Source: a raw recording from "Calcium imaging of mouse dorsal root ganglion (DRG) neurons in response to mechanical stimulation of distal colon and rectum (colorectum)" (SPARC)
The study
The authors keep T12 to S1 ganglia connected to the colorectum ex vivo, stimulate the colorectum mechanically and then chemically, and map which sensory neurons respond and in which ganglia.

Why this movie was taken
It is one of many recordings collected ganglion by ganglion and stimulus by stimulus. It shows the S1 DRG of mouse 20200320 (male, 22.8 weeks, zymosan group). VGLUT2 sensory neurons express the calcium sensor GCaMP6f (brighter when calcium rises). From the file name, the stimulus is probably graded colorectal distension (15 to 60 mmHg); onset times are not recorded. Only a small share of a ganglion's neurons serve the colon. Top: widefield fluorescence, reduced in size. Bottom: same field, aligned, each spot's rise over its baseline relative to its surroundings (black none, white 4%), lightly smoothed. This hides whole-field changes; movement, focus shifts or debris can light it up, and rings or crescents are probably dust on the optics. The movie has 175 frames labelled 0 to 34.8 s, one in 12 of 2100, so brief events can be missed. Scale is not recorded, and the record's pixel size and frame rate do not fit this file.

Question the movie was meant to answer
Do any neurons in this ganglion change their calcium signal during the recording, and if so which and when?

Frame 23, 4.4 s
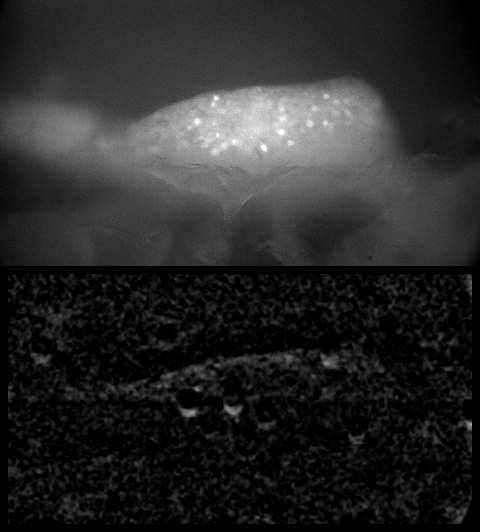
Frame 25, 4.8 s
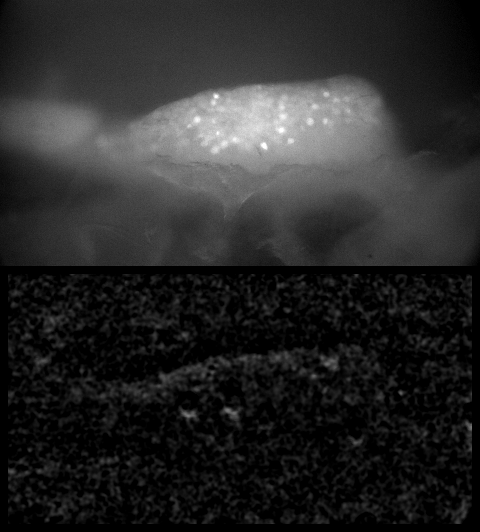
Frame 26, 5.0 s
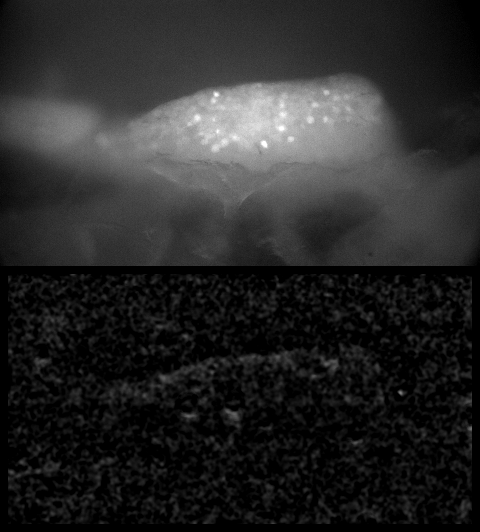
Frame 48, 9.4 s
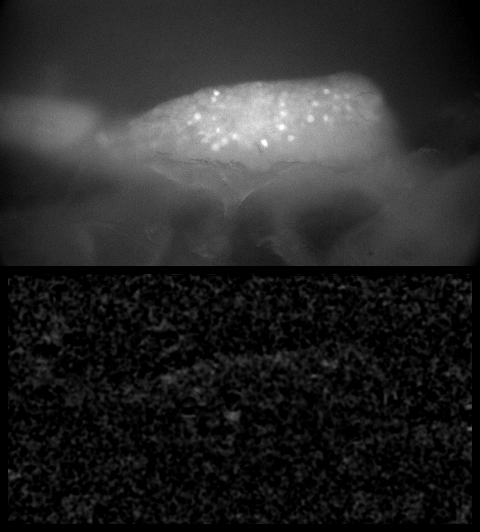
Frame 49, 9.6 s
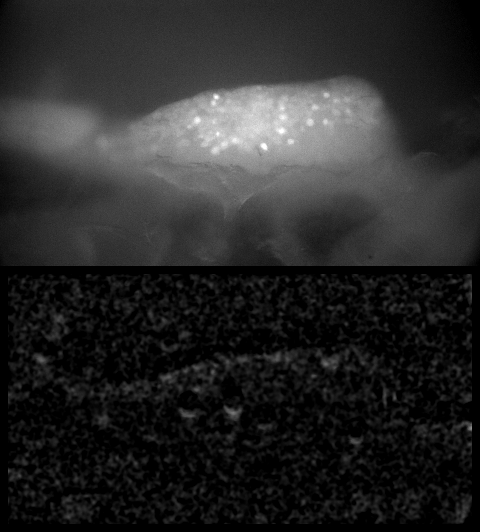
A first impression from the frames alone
A presumed out-of-focus neuron brightens repeatedly, independently of the pulls. Seen: by the notes, the patch rises 2-4% near 2.2, 10.6, 14.8, 26.9, 30.0 and 33.2-34.8 s. Events fall before any pull, during holds and during rests. In the aligned map the patch keeps the same place on the tissue although the ganglion moves by up to about five soma widths, whereas the dust marks change shape or reverse with position. Known: GCaMP6f rises quickly and decays more slowly after spike bursts. Inference: this is ongoing firing of a sensory neuron below the focal plane. Its cause (zymosan treatment, dissection injury or normal activity) is open.

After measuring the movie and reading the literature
A nerve-cell-sized spot flashes, even before any stimulus
In one mouse sacral sensory ganglion kept alive outside the body, a single cell-sized spot brightened 25 times across four recordings of about 35 seconds, twice before any movement was seen, much as a sensory neuron firing on its own would.

The first reader saw a faint patch at the narrow end of an S1 ganglion brighten repeatedly and inferred ongoing firing by a neuron below the focal plane. The brightening is real. A neuron is the best explanation; spikes, depth and cause are untested, because no block, refocus or full-rate trace was available.

I realigned the raw fluorescence on the ganglion's cells. The patch peaks six times at 2-4%, with a last climb cut off by the end of the file. At all six peaks the spot brightens while its surrounding ring stays flat. It lies about one soma width from the blurred round body, which shows only slow movement-related drift.

Movement is the main danger: the tissue shifts by up to 36 pixels. Displacement explains 4% of the signal, and all six peaks fall while the tissue is nearly still. Only 6 of 325 control spots show as many events.

The other recordings of this ganglion are the strongest test. Registration from the main movie predicts the active site within one pixel, and events occur there in four of four recordings, 25 in all. They are separate acquisitions, by displacement and trace correlation. The two shear movies are convincing: no control fluctuates as much, and 5 of 325 and 2 of 326 have as many events. Lyr2 distension is weak: 66 of 327 controls have as many events and displacement explains 38% of variance.

Is it independent of the stimulus? Mostly, but not fully shown. Two of 25 events precede any movement and five follow the last one. The main movie is equally bright in holds and rests. Against this, two movies have no event before onset, all three Lyr2 distension events fall in holds, and the pooled rate before onset is about half the later rate. Modulation by stimulation remains possible.

Could the processing have made it? Alignment and ratioing can create false events, as edge and dust controls show, but not a round, tissue-fixed blob with a flat ring. The display panel was not used for traces. Keeping one frame in twelve cannot invent the spot, but it makes counts and time courses approximate, and the true frame rate is uncertain. Counts also vary with threshold.

Spontaneous calcium transients in sensory ganglia are known: the nearest paper opened, PMC11017743, classified 7.9% of control neurons as active. What is left is one cell in one ex vivo sacral ganglion. Similar spots in a saline-group T13 ganglion give no reason to credit zymosan. The useful lesson is caution: an isolated transient during distension need not be a colorectal response.

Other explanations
1. Movement or focus artefact (about 5%). For: 36 px of motion; Lyr2_2d alone would not exclude it. Against: R2 with displacement is 0.04, 0.01 and 0.05 in the other three movies; events also in Lyr2 shear, with only about 6 px total shift.
2. Dust on the optics (<1%). Against: dust is fixed to the sensor and leaves crescents or tracks; this blob is round and follows the tissue.
3. Drifting debris (<1%). Against: return to one predicted tissue point in 4 of 4 recordings.
4. Response to the stimulus, or ongoing firing modulated by it (about 20%). For: Lyr2_2d and the lower pre-stimulus rate. Against: 2 of 25 events precede any movement, main shows no hold/rest difference, post-stimulus rate is not lower. A colorectal afferent with ongoing activity is not excluded.
5. Glial or vascular calcium (about 4%). Against: sensor expressed in VGLUT2 neurons, transients of about 1 s, soma-sized spot. Cell type not tested.
6. The visible neighbouring soma. Against: its trace correlates -0.10 and -0.14 with the patch in 2 of 2 shear movies.
7. Lamp flicker or panel processing. Against: the ring is flat and the signal is in the raw panel.

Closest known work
Nearest, opened (keyword passages): PMC11017743. Spontaneous GCaMP6s transients in L4 DRG neurons in vivo, in 23.9% of neurons after mBSA and 7.9% in saline controls (difference not significant), with lidocaine block. Same: spontaneous calcium transients in DRG somata. Differs: lumbar, in vivo, many cells, block done. New here: only one cell in one ex vivo S1 ganglion.
Opened: PMC6513768 (keyword search only), same group, L5-S1 ex vivo, evoked responses; no match for spontaneous or ongoing. PMC7991386, same method; evoked transients of 1.31 s.
Not opened, abstracts only: PMC6625980 (awake versus anesthetized DRG activity), PMC6529466 (spontaneous activity after nerve transection), PMC12140901 (clustered firing in injured ganglia).

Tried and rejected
A trace on the visible blurred soma (141,103) shows only slow movement-related drift. The automatic pick in Lyr2_2d landed on a displacement-following soma edge (144,98); replaced by the expected point, then checked by blind registration. The patch in the other movies was first picked as the most variable point in a small window, which favours finding activity; prediction from the main movie gives the same site within 1 px, but in Lyr1 shear the events change from 7 to 6, with 19.8 and 30.2 s lost and 22.6 s gained, so small events there are unreliable. Simultaneous recording of the Lyr1 and Lyr2 files was tested and rejected. The whole-field map in main is swamped by dust and padding. Scripts failed in checks.

